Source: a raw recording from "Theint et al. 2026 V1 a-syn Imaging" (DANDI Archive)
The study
Lewy body dementias involve alpha-synuclein aggregates in cortical neurons and impaired visual perception. The authors inject primary visual cortex (V1) of Thy1-jRGECO1a mice with alpha-synuclein pre-formed fibrils, which seed aggregates, or a control solution, and image the awake mice through a cranial window over the following months.

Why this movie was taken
It is one of many recordings, not selected for its content, made to measure spontaneous and visually evoked activity. Here the head-fixed mouse faces a black screen, with no visual stimulus, 5 months after injection; the file does not say which injection it received. Two-photon imaging of upper-layer V1, depth not given. jRGECO1a brightens in neurons and their processes when they fire; it does not report aggregates. Left: fluorescence. Right: rise above each pixel's 30th percentile in this clip, black 0% to white +60%; its faint flickering grain is photon noise. Pixels 1.1 µm. The 59.6 s excerpt (150 frames, 0.4 s apart, each averaging 4 raw frames at 10 Hz) comes from a 3000-frame recording. Frames were rigidly aligned; motion in depth remains and bleaching is uncorrected. Brief events are blurred by averaging, and the view may be rotated or mirrored.

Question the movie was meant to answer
How much spontaneous activity is there in this field, where, when, and in which structures?

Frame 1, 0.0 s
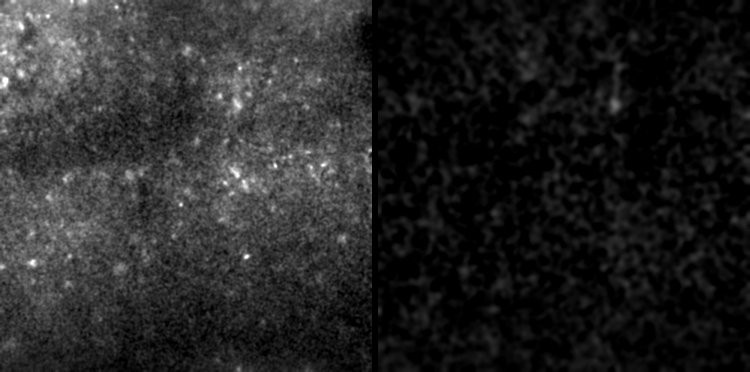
The neurons of upper-layer V1 are mostly quiet as the clip opens. Thy1 drives jRGECO1a mainly in excitatory pyramidal neurons, whose dendrites and axons intermingle as neuropil. When a neuron spikes, voltage-gated channels admit calcium, the sensor binds it and brightens, then dims over hundreds of milliseconds as pumps and buffers clear the calcium. With a black screen, any firing must come from ongoing cortical and thalamic drive or from the animal's behavioural state. Seeded alpha-synuclein, normally a presynaptic protein, could alter that balance, but the injection is unknown and aggregates are invisible here.

Resting fluorescence comes from diffuse neuropil with scattered compact puncta; few cell bodies can be outlined. Broad dim bands are probably shadows of overlying vessels. Many puncta are bright without any rise above baseline, so brightness alone is not activity; in other work, jRGECO1a accumulates in lysosomes, which may explain some of them.

One candidate stands out: a small structure in the upper cluster of puncta is modestly above its baseline, with a faint thin line running from it, possibly a dendrite with its soma or a thicker segment. The remaining rise is mostly noise-like, with no coordinated neuropil activation. Later frames must show whether this calcium signal decays or recurs.

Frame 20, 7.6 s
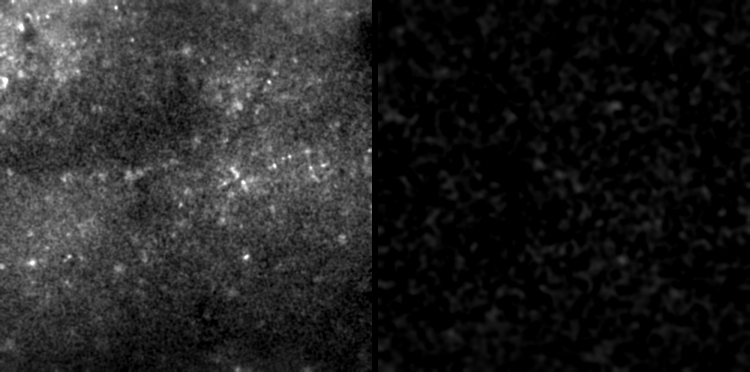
The active structure in the upper cluster fires a strong burst, then falls silent. Its calcium signal roughly doubles from the modest level at 0.0 s to a peak at the top of the +60% scale at 0.8 s, halves by 1.2 s, lingers weakly to 2.0 s and reaches baseline by 2.4 s. A climb over 0.8 s fits several spikes adding calcium faster than it is cleared. In other Thy1-jRGECO1a mice the signal halves within 110–180 ms after a visual response (PMC6181368), so a few later spikes may hold up the tail. The lit body is compact, about 9 by 14 µm, which fits a small soma or a thick dendrite. At 1.2 s the signal also extends from the opposite side of the spot, so a dendrite passing through the plane remains possible.

The same site shows a weak signal of about 10% that comes and goes from 6.0 to 7.6 s, perhaps a few renewed spikes. A second small spot, on the outer side of the cluster about 50 µm away, lights only at 2.0 s. The neuropil toward the lower right is weakly and diffusely raised early, then the whole field dims by about 3% near 4.0 s. Nothing activates field-wide, so spontaneous activity here is sparse, whatever the injection was.

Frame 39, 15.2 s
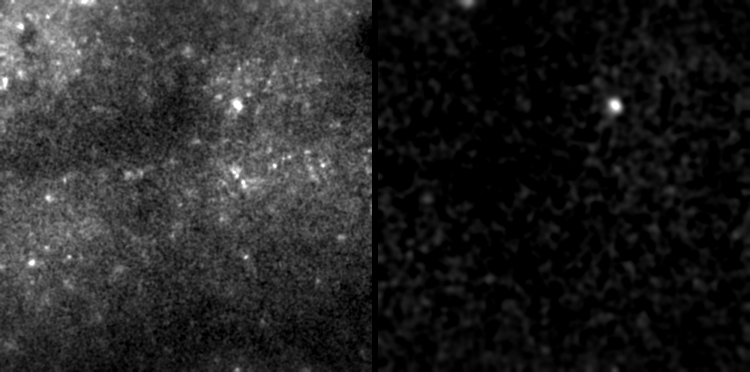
Sparse firing returns at the end of this interval, as the tissue moves. The structure in the upper cluster that was active at the start stays at or near baseline from 8.0 to 14.0 s, then climbs from 14.4 s to the top of the +60% scale by 15.2 s. The rise takes about 1.2 s, which fits a burst of spikes loading one neuron with calcium. Its compact, rounded shape, about 10 by 13 µm, makes a small soma or an obliquely cut thick dendrite more likely than a thin dendrite; no process is lit at the peak.

From 12.8 to 14.8 s the pattern of puncta across the field is disturbed, most at 14.0 s, and then recovers. Moving tissue suggests that the animal moved, so arousal may have helped to start the burst. The burst itself is probably real calcium, because it peaks after the pattern has largely returned.

A second structure at the upper edge rises at 14.0 s and stays raised to 15.2 s, and a small spot among the bright central puncta lights at 14.4 s. Shared input could link them, but both begin while the tissue is moving. Neuropil is slightly and diffusely raised from 12.0 s, too little to show a population event.

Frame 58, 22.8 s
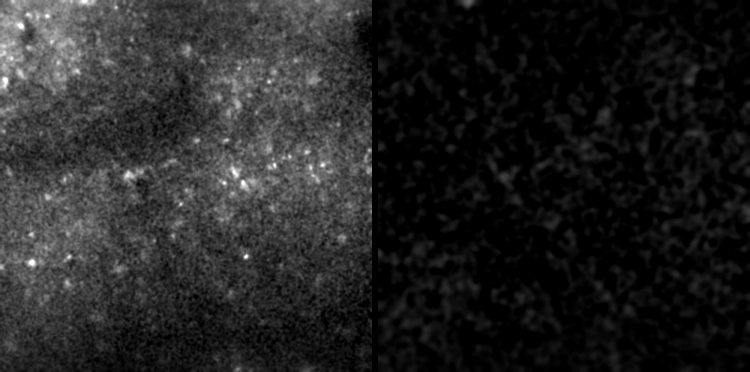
The active structure in the upper cluster fires repeatedly rather than once. Its calcium signal drops to less than half by 15.6 s and almost to baseline by 16.0 s, a fall fast enough for jRGECO1a. It then climbs again from 16.4 s, through a plateau at 17.2–17.6 s, to a second peak at 18.0 s that again reaches the top of the scale. This is a second full burst, as strong as the one at 15.2 s. Smaller rises at 19.2, 20.4 and 21.2–22.0 s suggest a few further spikes, and by 22.8 s the signal is almost gone.

The upper-edge structure fires on its own schedule. It is raised at 16.8 s, strongest at 19.6–20.0 s, when it reaches the top of the scale while the cluster structure is at baseline, and weaker at 22.0 and 22.8 s. It is near baseline at 18.0 s, when the cluster structure peaks. The two are therefore probably driven separately, although the edge cuts off part of this structure. An elongated structure left of centre brightens weakly at 17.6 s, possibly a dendritic segment. Neuropil is diffusely raised by only 2–3% at 21.6 s, and no population event develops.

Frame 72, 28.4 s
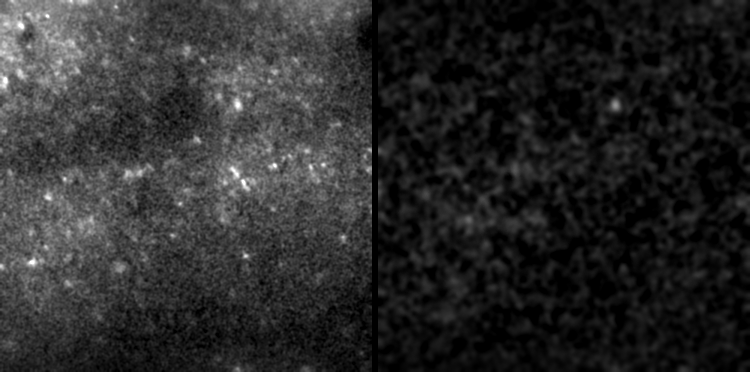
Sparse firing continues, now in three places at different times, which fits separately driven neurons better than a shared population event. The upper-cluster structure fires twice in quick succession: it jumps from baseline at 22.8 s to a strong signal at 23.2 s, decays to a weak one by 24.4 s, rises again to a smaller peak at 24.8–25.2 s, and is near baseline by 25.6 s. It brightens modestly once more at 28.0–28.4 s. Its repeated recovery at the same spot supports recurrent bursts.

A compact structure left of centre is faintly raised from 23.6 s, clearer at 24.4 s, peaks at 25.6 s and fades by 27.6 s. Thin processes running from it light at 24.4 and 25.6 s, so calcium probably rises in a dendrite joined to a thicker segment or small soma. This structure has also grown slowly brighter since about 15 s, so some of its weak signal may be slow drift rather than firing. At 26.4 s a spot among the bright central puncta rises for one frame and is gone by 26.8 s, perhaps a short burst or movement into focus.

By 28.4 s neuropil is weakly raised over most of the field. Mild synaptic drive is possible, but the puncta also lose contrast in that frame, so a depth shift may contribute.

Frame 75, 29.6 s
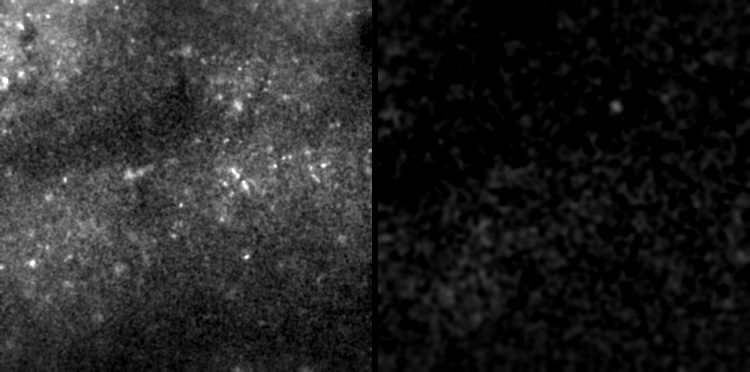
The neuron in the upper cluster fires again, and its calcium builds up rather than jumping. The compact structure climbs from a modest rise at 28.4 s through 28.8 s to a clear peak at 29.2 s, which fits several spikes adding calcium faster than it is cleared. No attached process is clearly lit. It then falls steeply by 29.6 s, to a little under 40% of its peak, but is not yet back to baseline. The bursts at 15.2 and 18.0 s lost about half their signal in the same time, so clearance by pumps and buffers, followed by a fast sensor, is enough to explain the fall.

The dendrite-like structure left of centre shows hardly any rise above baseline at 29.6 s, so it is probably not firing. Neuropil dims by 1–2% over the upper part of the field while staying weakly raised lower down. The pattern of fine puncta holds steady meanwhile, so the cause of this uneven dimming cannot be told. With no other convincing event, activity remains sparse and dominated by this one site.

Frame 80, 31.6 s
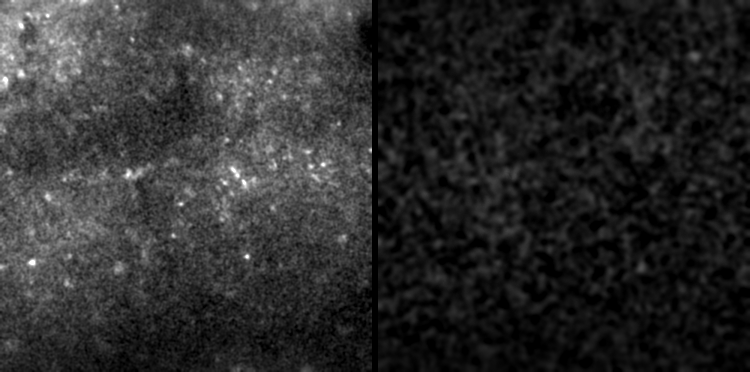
The neuron in the upper cluster falls silent: its remaining calcium signal is essentially gone by 30.0 s and does not return at that spot through 31.6 s. This completes the fall that began after the 29.2 s peak and fits the end of a burst, with calcium being cleared. The structure returns to its usual dim resting brightness in raw fluorescence, so it has not clearly left the plane.

The elongated, dendrite-like structure left of centre rises weakly at 30.0 s, leaves a trace at 30.4 and 30.8 s, and is lost in the background by 31.2 s. A brief, small dendritic calcium transient is possible, but the signal is too small to exclude a slight focus change.

Neuropil stays low in the upper field at 30.0–30.4 s, then every part of the field brightens together, by 2–4%, at 31.6 s. The puncta keep their pattern and contrast, so a depth shift is not evident. Weak widespread synaptic drive, a change in blood volume or a fluctuation in illumination could each do this, and nothing in the movie separates them.

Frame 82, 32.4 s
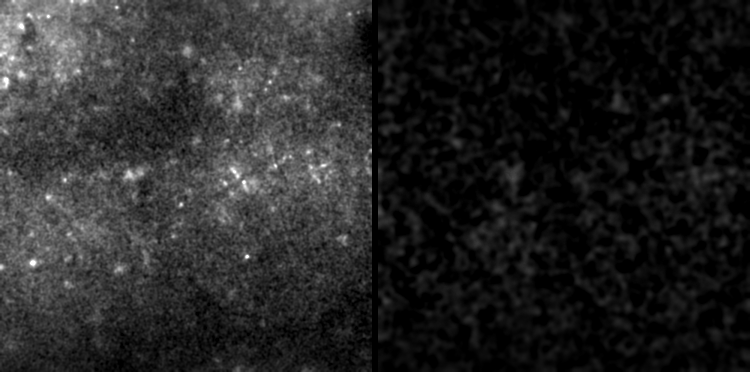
Firing stays minimal, and no neuron produces a convincing burst. At 32.0 s the elongated, dendrite-like structure left of centre rises weakly, together with two small spots in and just above the bright central puncta; one of these lies where a brief rise occurred at 26.4 s. By 32.4 s the two spots are gone, and only a fainter, more spread-out patch remains on the elongated structure. Brief, small calcium transients in dendrites are possible, but signals this small and short could also come from a slight local focus change.

The neuron in the upper cluster remains without a clear transient: its site is only about 10% above baseline at 32.0 and 32.4 s, little more than noise.

Neuropil loses the faint, even rise it had at 31.6 s, most clearly in the upper field. A reversal within 0.8 s argues against sustained drive, but brief synaptic input would also fade this fast with jRGECO1a, and the puncta pattern does not change, so the cause stays open.

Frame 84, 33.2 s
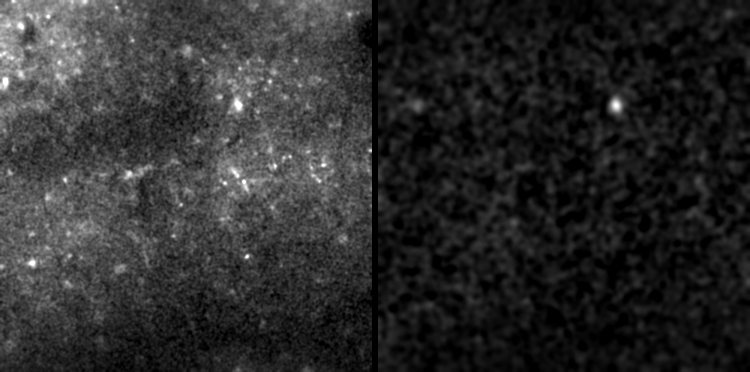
The neuron in the upper cluster starts a new burst after about two seconds of near silence. Its calcium signal climbs from a barely visible patch at 32.4 s to a modest rise at 32.8 s, then steeply to the top of the scale by 33.2 s, comparable to the strong events at 15.2 and 18.0 s. In hindsight, the faint patch at 32.4 s was probably the start of this rise. A climb over about 0.8 s fits several spikes adding calcium faster than it is cleared. The signal stays compact, about 9 by 13 µm, with no process lit, as expected if a small soma or thick dendrite is cut across.

The surrounding puncta keep their pattern during the climb, so refocusing is unlikely to explain a rise of this size. The dendrite-like structure left of centre shows no clear rise.

A weak spot at the far left at 33.2 s barely exceeds noise. Neuropil brightens faintly over the whole field at 33.2 s, by about 3%, against more than 50% in the neuron. Weak common input may accompany the burst, but the strong firing is local to one neuron.

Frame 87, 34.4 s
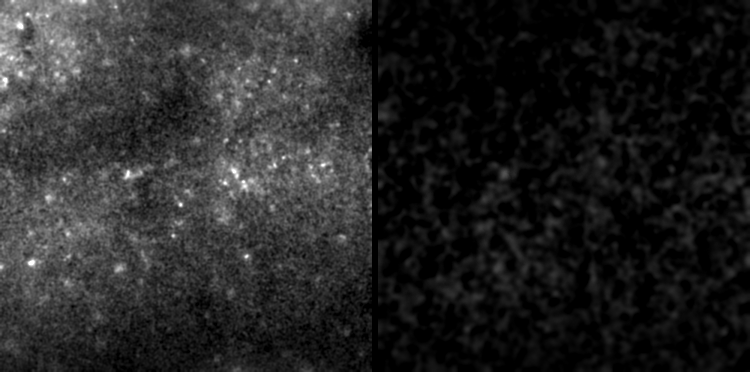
The neuron in the upper cluster stops firing almost as soon as its burst peaks. Its calcium signal collapses from the top of the scale at 33.2 s to a weak remnant at 33.6 s, about 40% of the peak, and is almost gone by 34.0 s. The earlier bursts at 15.2 and 29.2 s fell along nearly the same course, leaving 38–45% after 0.4 s and about 12% after 0.8 s. In other Thy1-jRGECO1a mice the signal halves in 110–180 ms (PMC6181368). Normal calcium clearance therefore explains this fall without the neuron leaving focus. Unlike the 15.2 s event, no second burst follows at once.

The dendrite-like structure left of centre rises weakly at 33.6 s, loses that rise by 34.0 s, and a fainter spot shows slightly farther along at 34.4 s. A small dendritic transient is possible, but the shifting position could also mean slight movement.

Neuropil stays faintly raised across the field through 34.0 s, then dims by 34.4 s, most in the upper field. The puncta pattern stays steady, so this does not clearly indicate tissue movement. No population event develops.

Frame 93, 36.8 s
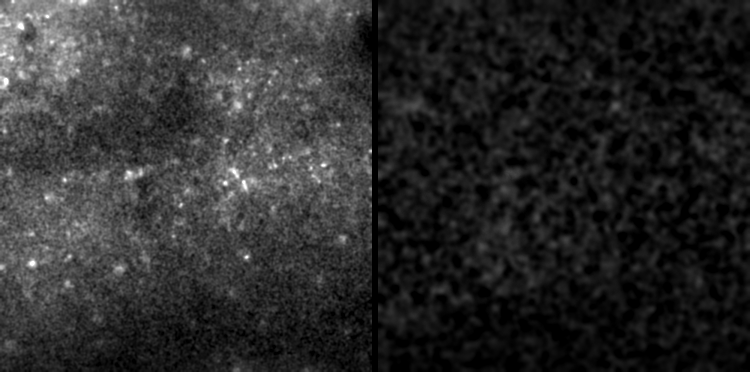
Activity is low, with no burst from the upper-cluster or left-of-centre structures between 34.4 and 36.8 s. The neuron in the upper cluster stays at baseline through 36.4 s. At 36.8 s a faint patch appears at its site, about 15% above baseline, with a soft spot in raw fluorescence. It may be one or a few spikes, or a slight change of focus.

The clearest local event is a compact spot at the far left border, which rises to nearly 30% at 34.8 s and is gone by 35.2 s. A brief calcium transient in a small process or a soma cut by the border is possible; a small shift at the border could look similar, but the rest of the puncta pattern is steady in that frame.

The dendrite-like structure left of centre keeps a weak, flickering signal, slightly clearer at 36.0–36.4 s, too small to separate firing from movement. Neuropil brightens faintly in every part of the field at 36.8 s, by 2–4%, as at 31.6 s. The puncta stay sharp, so a depth shift is not evident; weak widespread drive or a non-neuronal brightness change would look alike.

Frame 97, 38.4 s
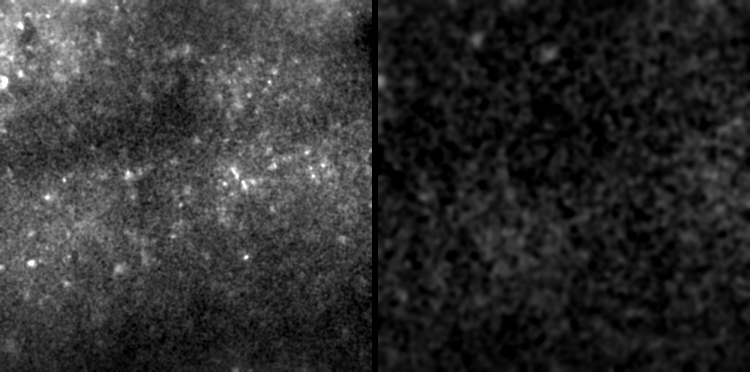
The neuropil shows its broadest brightening so far, just after the tissue moves, while no neuron fires a strong burst. At 37.2 s the puncta across the field blur and lose contrast for a single frame, probably because the animal moved. The pattern is restored by 37.6 s, and at 38.0–38.4 s the whole field is brighter by about 2–6%, most toward the right margin and lower middle. Because the puncta look normal again by then, lost focus does not explain the rise. Arousal linked to movement could bring weak synaptic and axonal calcium to many fine processes at once, but a blood-volume or illumination change is not excluded.

Weak local signals accompany it. By 38.0 s two compact spots rise in the upper left of the field, both still present at 38.4 s, and a structure at the left border rises from 37.6 s, peaks at 38.0 s and begins to fade. Small calcium transients in separate dendrites or somata sharing input are possible, although one spot lies beside a structure already visible at rest.

The faint patch at the site of the upper-cluster neuron is gone by 37.2 s, and the cell shows only about 10% or less through 38.4 s.

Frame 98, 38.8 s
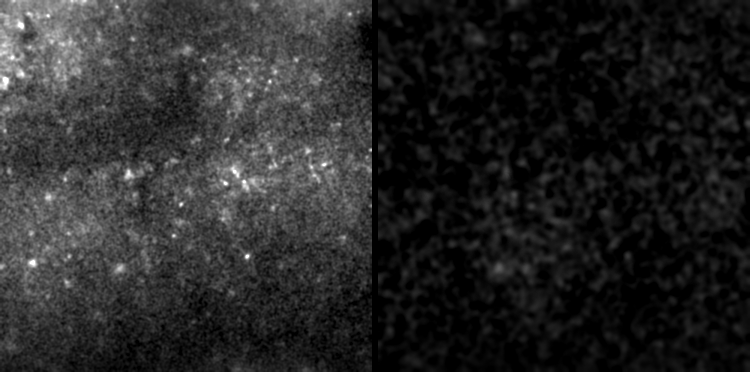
The neurons return to near silence, and the weak activity of the previous second does not develop into a burst. Of the two compact spots in the upper left, one is gone by 38.8 s and the other leaves only a trace, while the left-border structure is back near baseline. Small calcium transients being cleared would look like this, and the puncta pattern stays steady, so a depth shift is not needed to explain it. The neuron in the upper cluster stays silent.

Neuropil loses most of its broad rise within 0.4 s everywhere, with a weaker trace persisting lower in the left half of the field. Such a quick fall argues against sustained synaptic drive, but a brief volley would also fade this fast with jRGECO1a. A weak spot at lower left coincides with a structure already visible at rest. It has been faintly raised for several seconds, so slow drift of the plane fits it better than a new burst.

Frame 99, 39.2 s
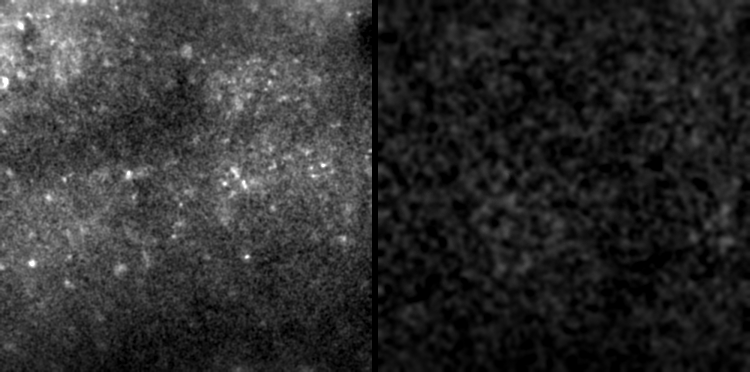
No neuron fires a clear burst in this interval. The neuron in the upper cluster stays close to baseline. The weak lower-left spot stands out less at 39.2 s mainly because its surroundings brighten; it keeps a low, steady signal, which fits slow drift better than firing.

The main change is in the neuropil, which brightens again over the whole field within 0.4 s, by about 2–6%, nearly as much as at 38.0–38.4 s. All parts rise together, including the shadow bands, while the puncta keep their pattern and contrast, so a depth shift does not explain it well. Mild widespread synaptic drive could lift calcium in many fine processes at once, perhaps in the same aroused state that followed the movement at 37.2 s. A change in blood volume or illumination would look the same, so this cannot be called a population event.

A few weak patches near the right margin stand out slightly, in a region that also rose at 38.4 s. Local dendritic or axonal activity is possible, but they barely exceed noise.

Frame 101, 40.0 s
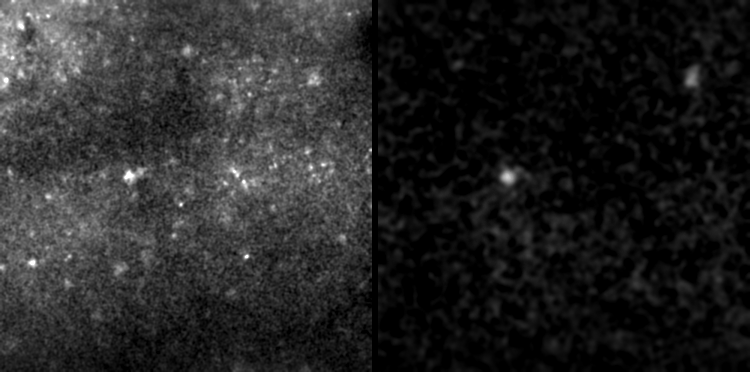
Two separate structures brighten almost together, ending the near silence. Left of centre, a compact structure already visible at rest shows only a trace at 39.6 s, then rises strongly by 40.0 s, with a faint short extension on one side. This fits a few spikes loading calcium into a small soma or thick dendritic segment, probably the one that lit with thin processes at 25.6 s.

Far on the outer side of the upper cluster, an elongated weak rise at 39.6 s becomes a clearer, moderate signal by 40.0 s. It lies nearly 90 µm from the neuron that burst earlier, which is at baseline, so it is another structure. Its elongated outline, about 10 by 19 µm, would fit a thick dendrite running in the plane or an elongated soma. Shared input could recruit both active structures, but one near-coincidence does not show it.

Neuropil loses its even rise throughout the field between 39.6 and 40.0 s. A slight focus change cannot be excluded, but the puncta pattern stays close to normal, so it is unlikely to produce either signal. With the neuropil falling, this is local activity, not a population event.

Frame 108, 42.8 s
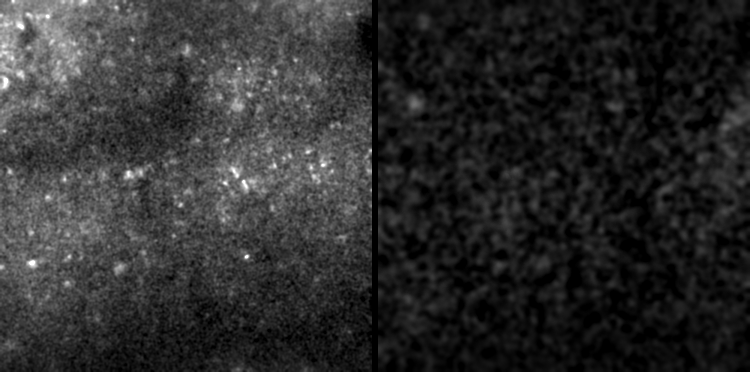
The left-of-centre neuron completes a brief burst and recovers. Its calcium rises further to the top of the scale at 40.4 s, is still clear at 40.8 s and is back at its recent resting level by about 41.2–41.6 s. Several spikes followed by pumps and buffers clearing calcium would give this course, and the fall is as quick as in the upper-cluster bursts. The compact body and its short extension remain visible at rest afterwards, so loss of focus need not explain it.

The separate outer structure was already fading at 40.4 s and is gone by 40.8 s, so the two events overlap only briefly. The neuron that burst earlier in the upper cluster stays silent through both and shows only a faint patch at 42.8 s, about 14% above baseline.

Neuropil, low while the burst peaked, brightens faintly over the whole field at 42.8 s, by 3–4%, with a weak compact spot at upper left and a raised patch at the right margin. The puncta pattern is unchanged, so a depth shift is not evident; weak common input remains possible, but no population event is shown.

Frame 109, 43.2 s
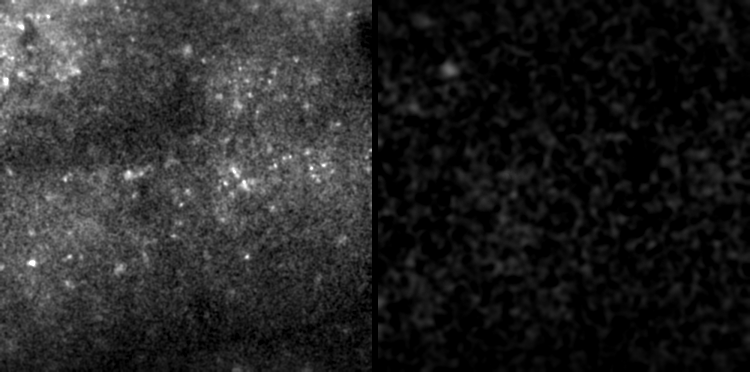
No neuron bursts here, and activity falls back to a low level. The faint patch at the site of the upper-cluster neuron halves by 43.2 s, which could be a very small transient being cleared or noise. The left-of-centre neuron stays at its resting level and remains visible, showing that it is in view but silent.

The only local rise is a compact, modest spot at upper left, about 22% above baseline, where a structure also brightens in raw fluorescence. The spot that was lit at 42.8 s fades at the same moment, but it lies more than 50 µm away, so these are two structures rather than one that shifted. Small calcium transients in separate dendrites or cells would fit, though both are too weak to exclude a local focus change.

Neuropil loses its broad rise within 0.4 s in every part of the field, while traces persist near the right-hand puncta and at lower left. The puncta pattern does not change, so the fall could mark the end of a brief, weak common drive or a non-neuronal brightness change.

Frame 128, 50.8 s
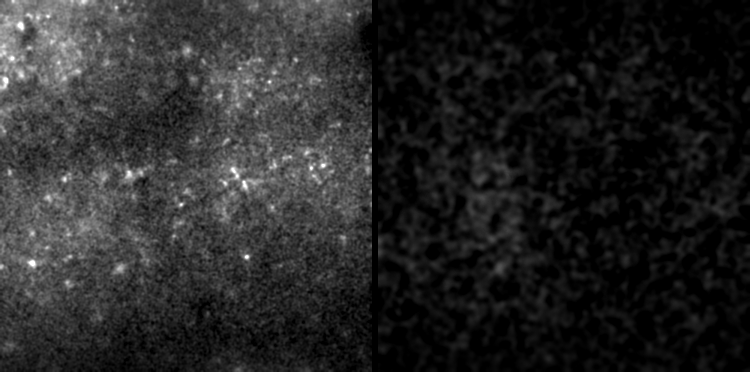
Three structures fire briefly in this interval, the first two near 45.6 s. The left-of-centre neuron is at rest at 44.4 s, brightens clearly at 45.6 s in both panels, stays raised through 46.4 s and is back near rest by 47.2 s. A weaker compact spot on the outer side of the upper cluster starts at 45.2 s, peaks at 45.6 s and is gone by 46.0 s. A few spikes, with calcium then being cleared, would fit both.

The left-of-centre site is the one that burst at 40.0–40.8 s. The outer spot is not the earlier partner: it lies nearly 40 µm from the structure that lit at 40.0 s, on the side toward the cluster. Two near-coincidences with different partners give little support for a fixed shared input.

At 48.8–49.2 s a compact structure at the left border rises to about 33%, at the place that lit for one frame at 34.8 s, then falls by 49.6 s. Recurrence at one spot favours a real calcium transient in a process or soma cut by the border.

A patch at the right margin is weakly raised at 44.0–44.8 and 47.2 s, possibly local activity. A faint, diffuse neuropil rise persists around and below the left-of-centre neuron from 47 s, and no population event develops.

